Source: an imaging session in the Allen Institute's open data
# Fast motion quiets the upper layers of visual cortex, and they rebound when it stops

A drifting grating is the standard way to switch on the visual cortex, and the grey screen between gratings is usually treated as rest. In the upper layers of this mouse's primary visual cortex, it was not that simple. When the stripes moved fast and the mouse sat still, the excitatory population fell quiet, and it rebounded when they vanished. Nearly one cell in five was more active in the grey gap after a fast grating than during it, twice as many as did the opposite. The few cells that preferred fast motion lay mostly in a narrow range of depth, at about 200 to 225 µm.

All measurements below come from one hour in one mouse. Results from other studies and guesses about mechanism are marked as such.

## The circuit and the experiment

Pyramidal cells in layer 2/3 take visual signals from layer 4 and the thalamus, combine them with input from their neighbours, and send the result to other cortical areas. They fire sparsely and are held in check by inhibitory interneurons. Parvalbumin cells inhibit them near the cell body, somatostatin cells inhibit their dendrites, and VIP cells release them by inhibiting the somatostatin cells.

The mouse, a four-month-old female, expressed the calcium indicator GCaMP6f in excitatory cells of the Cux2 line, which labels layers 2/3 and 4. A two-photon microscope followed 937 cells in eight stacked planes, each 400 µm wide, at nominal depths of 81 to 250 µm, about 9.5 times a second. Interneurons were not recorded.

The mouse had no task. It watched 1,093 gratings drifting in eight directions, each lasting two seconds and followed by one second of grey. On 27 further trials the screen stayed blank. In a contrast series, gratings drifted at one cycle per second (1 Hz) with contrasts of 5 to 80%. In a speed series, contrast stayed at 80% and the drift rate ranged from 1 to 15 Hz, or 25 to 375 degrees per second. Stripe width never changed, so speed and flicker rate rose together. Each series ran for 14 minutes, and both were repeated after six minutes of grey. The mouse ran for only 7% of the time, and the numbers describe the still animal unless running is mentioned.

"Activity" means large calcium transients, which probably reflect bursts of spikes, with each cell scaled to its own average. By this measure 497 cells (53%) were tuned, meaning that they responded to some directions of drift more than others.

## 1. Speed turns the population's response upside down

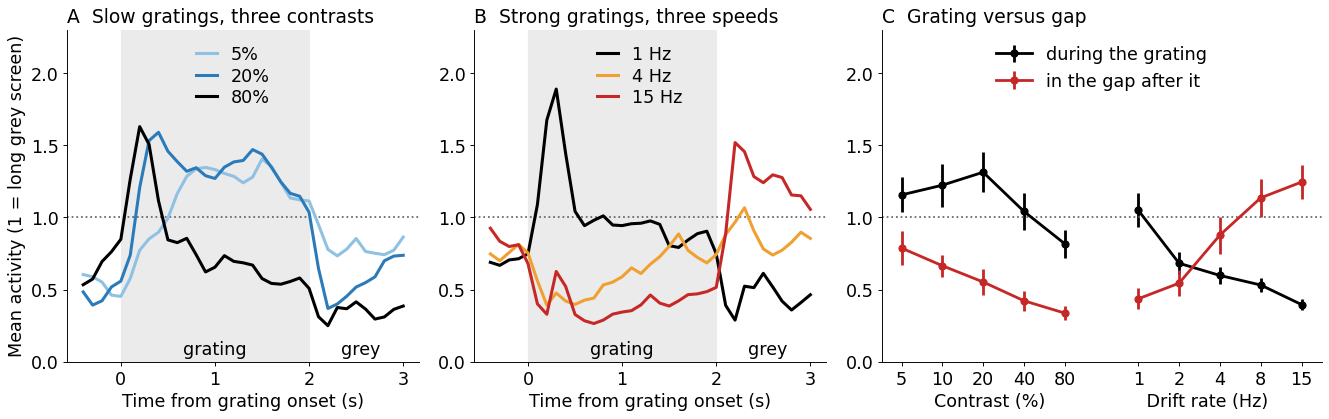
Panels A and B follow mean activity through a grating and the gap after it, with the level during the long grey period set to 1. A strong 1 Hz grating produced a brief surge, peaking 0.2 to 0.3 seconds after onset, and left a trough when it ended. Activity averaged 1.05 during this grating in the speed series and 0.44 in the gap. A 15 Hz grating did the reverse: 0.40 during the grating and 1.24 afterwards. The two curves crossed between 2 and 4 Hz (panel C, with 95% intervals). Blank trials reached about 1.1 at the same moment, so much of the rebound was a recovery, with a brief peak on top.

Averaged over directions, no contrast or speed raised the population much above its level on an empty screen. The most effective, 20% contrast, reached 1.31, although faint gratings moving front-to-back reached 1.6 to 1.9. In the still mouse, gratings mainly changed which cells fired and when.

The reversal is more certain than the depth of the suppression. A more inclusive estimate of firing, which also counts small fluorescence changes, gave 0.92 during the 15 Hz grating and 1.67 after it, against 1.17 and 0.75 for 1 Hz. The surrounding mesh of axons and dendrites also dimmed during fast gratings and brightened afterwards, at every depth.

Other work, in anaesthetised mice, shows that the visual thalamus responds at higher drift rates than the cortex does (Camillo and colleagues, 2020). A plausible explanation is therefore that fast gratings still reach the cortex and recruit its interneurons, but supply too little excitation to most layer 2/3 pyramidal cells to overcome that inhibition. Fast drift was shown only at 80% contrast, so the quiet may require high contrast as well as speed.

## 2. The gap holds an early burst and a late recovery

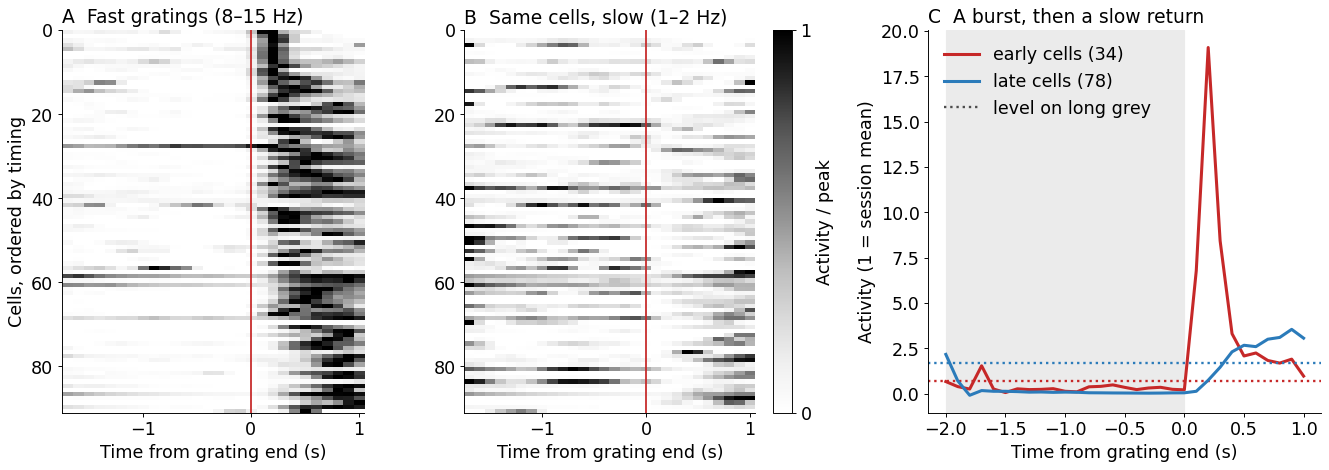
After 8 and 15 Hz gratings, 170 cells (18%) were reliably more active in the gap than during the grating, where chance would give about nine. I call them gap cells. By the inclusive estimate, nearly half of all cells qualified. Only 80 cells showed the opposite pattern in their large transients. For strong gratings at 1 to 2 Hz the balance was the usual one, with 254 cells favouring the grating and 59 the gap.

Panels A and B show the 91 gap cells that could be identified from the first half of the session alone, as they behaved in the second half. Of these, 88 kept their preference, and together they were more than ten times as active in the gap as during fast gratings. Stray light from neighbouring processes does not explain this, since 94% of all gap cells still brightened when the whole surrounding signal was subtracted. Individual cells were nonetheless sparing. The typical gap cell gave a large transient after 11% of fast gratings, compared with 1% in an equally long period just before the grating ended.

Each cell had its own timing, which it tended to keep between the halves of the session (rank correlation 0.57). The timings formed a continuum whose two ends behaved differently (panel C).

The 34 earliest cells fired a burst that peaked 0.2 seconds after the grating vanished. They were typically about eight times more active in the gap than on long grey, so the burst was a true overshoot. They did not respond to just any change on the screen: the end of a fast grating drove them about ten times more strongly than its beginning.

The 78 latest cells climbed slowly and were still near their peak when the next grating arrived. These cells were active on an empty screen anyway. On trials not used to pick them out, they rose less than in panel C: their average over the gap matched their level on long grey, and they climbed no higher than on blank trials. Gratings silenced them in a graded way, to 78% of their grey level at 5% contrast, 19% at 80% contrast, and 10% or less during fast drift. Their gap firing looks like the return of activity that the grating had interrupted.

## 3. The early burst reflects the stripes' orientation, but hardly their direction

During a fast grating, the whole population identified its direction on 94% of held-out trials, where guessing gives 12.5%. Afterwards the gap cells managed only about a quarter of trials, and just 13 of the 170 responded reliably differently across the eight directions. Yet they distinguished a preceding fast grating from a slow one on 87% of trials.

What they did retain was mostly the orientation of the stripes. Gap cells identified which of the four orientations had just vanished on about half of trials, twice the rate of guessing, but told the two opposite directions of drift apart on fewer than 60%, where guessing gives 50%. The early cells were the selective ones. About a third of them were tuned to orientation in the gap, and on held-out trials the group fired 2.7 times more after each cell's best orientation than after the one at right angles (1.7 times by the inclusive estimate). Late cells recovered much alike after every orientation.

Gap cells were not a separate class of untuned neurons. In all, 103 of them were tuned to direction while some grating was on the screen. Of the 89 tuned in the contrast series, 61 preferred contrasts of 20% or less, and only three gap cells were tuned with a preference for 8 or 15 Hz. Their gap response was about the same after the direction they preferred on screen as after any other. The same cell could thus signal one direction of slow, faint motion and also the end of fast motion.

The weak dependence on direction argues against a motion aftereffect. Orientation is also known to survive in the later response that follows a briefly flashed grating in mouse visual cortex (Funayama and colleagues, 2015). My guess is that late cells are simply released from inhibition pooled over all directions, while early cells also receive an orientation-selective drive when the stripes vanish.

Suppression alone is not enough to produce a rebound. Strong slow gratings also suppressed the late cells, yet left the population at its quietest. Slow gratings may additionally fatigue the excitatory inputs that a rebound needs. The gap signal could also be inherited from the retina or thalamus, where cells suppressed by contrast are known to exist. This recording cannot separate those origins.

## 4. Cells that prefer fast motion gather in a narrow range of depth

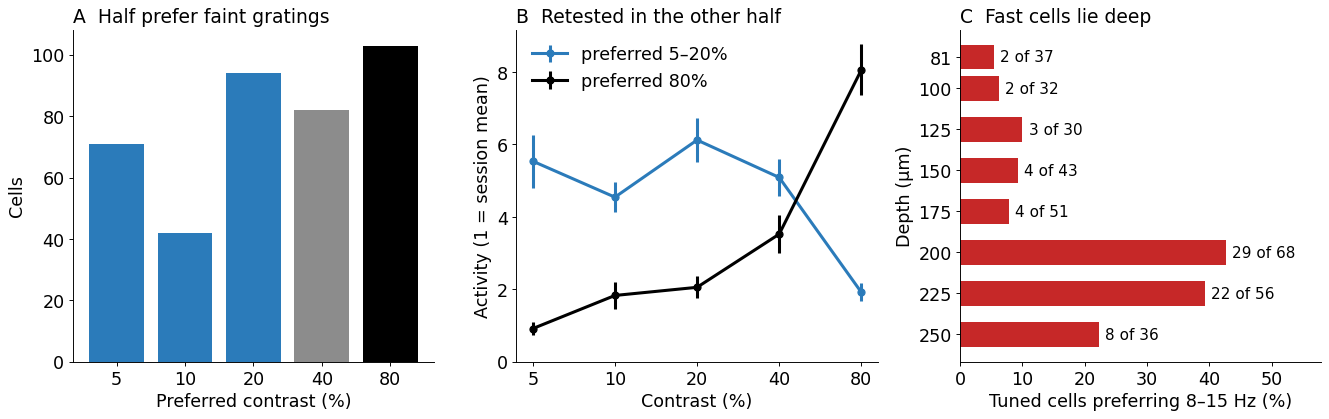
Of the 353 cells tuned in the speed series, 63% preferred 1 or 2 Hz and 74 cells (21%) preferred 8 or 15 Hz. These fast cells were unevenly placed (panel C). In the five planes from 81 to 175 µm they made up about 8% of tuned cells. Just 25 µm lower they made up 43%, and at 225 µm, 39%. The share dropped again to 22% at 250 µm. The excess at 200 and 225 µm appeared in both halves of the session, and among cells with strong and weak signals alike.

Mean activity traced the same band. A 15 Hz grating cut it to 0.23 of the grey level in the upper five planes and to 0.21 at 250 µm, but left it at about 1.1 in the two planes between. The band's lower edge rests on one plane, and at 225 µm nearly all the fast cells lay in one half of the field, so it may be tilted or patchy. Gap cells were spread more evenly, making up 19% of cells in the upper five planes and 16% in the lower three.

Fast cells were almost silent on grey, typically at 4% of their session average, compared with 32% for cells preferring slow drift. They carried a precise message through an otherwise quiet network: even at 15 Hz, the population identified direction on 83% of trials, and the fast cells alone did as well as all cells together.

Responsiveness is known to increase from layer 2 down to layer 4 (O'Herron and colleagues, 2020), but a steady increase would not explain the fall at 250 µm. The band may mark cells that receive more direct input from thalamic neurons that follow fast motion well. That is a guess, and the depths are nominal, so the band cannot be placed firmly within a layer.

## 5. Half the tuned cells prefer faint gratings

Of the 392 cells tuned in the contrast series, 207 (53%) responded best at 20% contrast or less, and only 103 (26%) at 80% (panel A above). The preference survived retesting (panel B). Cells that favoured a faint grating in one half of the session gave two to three times more fluorescence to it than to 80% contrast in the other half. As a group they responded about equally from 5 to 40% and collapsed at 80%. Their share did not change systematically with depth.

These cells also leaned towards one direction. Of the faint-preferring cells, 102 preferred motion within 45 degrees of front-to-back and 53 preferred the opposite sector. Cells preferring higher contrasts split more evenly, 75 to 61. More activity did not mean more information, though: direction could be identified on about two-thirds of trials at 5% contrast and on over 90% at the two highest contrasts.

Both the preference and the directional bias agree with earlier work in this mouse line (Millman and colleagues, 2020). There, VIP cells responded to faint front-to-back motion and somatostatin cells to high contrast. Pyramidal cells are therefore probably released from inhibition by weak stimuli and restrained by strong ones. The time course here fits, since the 80% grating drove a full initial surge before activity sank to 0.62 of the grey level in its second half.

## 6. Running amplifies responses to gratings but not to their ending

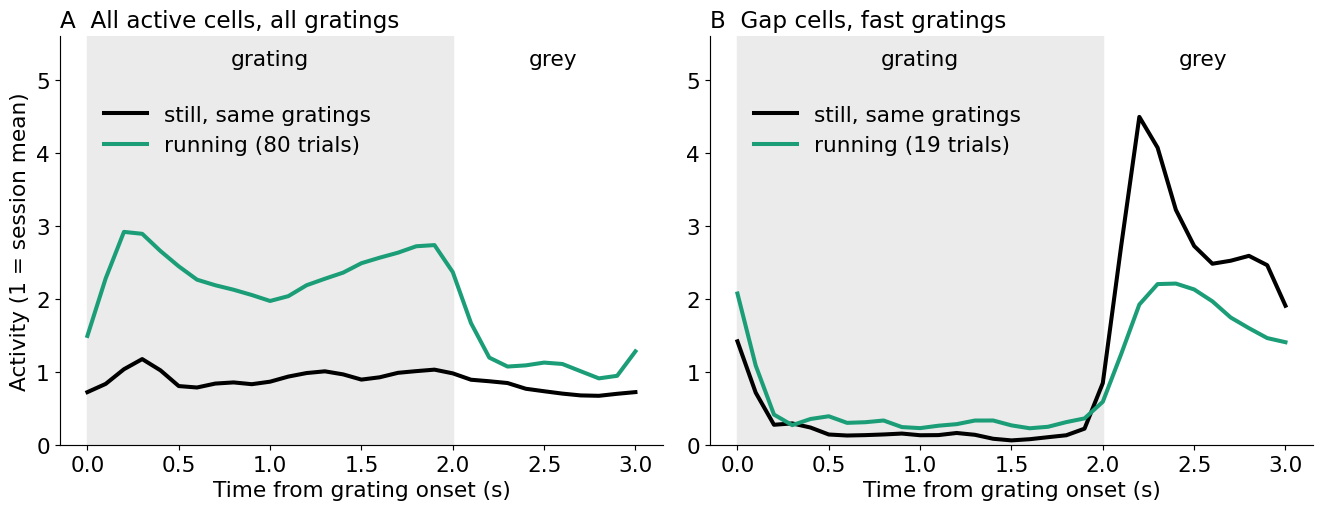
When the mouse ran, activity during gratings was 2.6 times that for the same gratings at rest (95% interval 2.3 to 3.0; 1.5 times by the more inclusive estimate). The increase appeared in virtually all of some 20 episodes of running. It acted like a multiplication, raising responses 2.3-fold both in a cell's preferred direction and at right angles to it. On the long grey screen, running raised activity only 1.1-fold, although just 21 seconds were available for that comparison. This dependence on the stimulus argues against simple movement of the brain under the microscope.

The gap response did not share in the gain. On the 19 running trials with fast gratings it was about 0.6 of its size at rest (interval 0.4 to 1.0). That is too few trials to establish a reduction, but it shows that running does not create the gap response. Indeed, the population's reversal disappeared on those trials, with activity at 0.91 of the grey level during the grating and 0.75 after it.

Running is known to raise the gain of these cells, probably through disinhibition (Heintz and colleagues, 2022). Less inhibition during a grating would leave less to rebound from, although gap cells here remained largely suppressed during fast gratings even while the mouse ran. Nor did running specially favour faint stimuli, as the VIP account might suggest. The gain was 2.2 for faint gratings, on only 17 trials, and 3.0 for strong slow ones.

## 7. Responses adapt within seconds, while direction preferences hold

Responses changed in opposite ways during a single grating. Cells preferring 80% contrast at 1 Hz faded, giving 0.63 as much activity in the second half of their best grating as in the first. Those preferring 4 or 8 Hz built up, roughly doubling their activity. The inclusive estimate lowered both ratios, to 0.42 and 1.08, so the difference is firmer than the build-up itself. It belonged largely to the drift rate rather than the cell, since the cells that built up at 4 or 8 Hz faded slightly, to 0.89, when shown 1 Hz. Other work attributes fading to parvalbumin input and build-up to a subset of somatostatin cells (Heintz and colleagues, 2022), so drift rate may shift the balance between the two.

Adaptation also bridged the gap. In the contrast series, an 80% grating lowered the next response by 17% compared with a preceding faint one. Repeating a direction had little effect in that series and raised responses by about 14% in the speed series, so there was no general rule of repetition suppression.

Large transients in the first 90 seconds of the session ran at about 1.5 times their later level, although the inclusive estimate showed no such excess. Beyond that there was no rundown. Mean responses changed by 2% between the two contrast series and rose by about 16% between the two speed series.

Among cells tuned in both repeats, 34 minutes apart, 89% kept exactly the same preferred direction in the speed series and 79% in the contrast series. Counting every cell tuned in the first repeat gives 84% and 70%. Half or more of the changes were reversals along the same axis. Direction is probably fixed by a cell's excitatory inputs. Preferred drift rate was identical in 60% and preferred contrast in 44%, against just over 20% by chance. Much of that scatter is trial-to-trial variability, since alternate trials drawn from the same periods agreed in only 69% and 60% of cells.

## What remains open

No pupil or eye measurements were available. Changes of arousal in the still mouse, or eye movements when a fast grating ends, could contribute to these results. The image also brightened by 10 to 27% over the hour, so slow changes deserve caution. For example, the one grating shared by both series evoked 1.3 times more large-transient activity in the speed series, but the series ran at different times, and I do not count that as an effect of context.

The inhibitory account makes a testable prediction. Some interneurons in this layer should be driven by 8 to 15 Hz gratings in every direction and should stop promptly when the grating ends. Silencing them should remove the quiet during fast motion. If the early burst survived, it would point to an excitatory signal that the stripes have gone, rather than a rebound from inhibition.

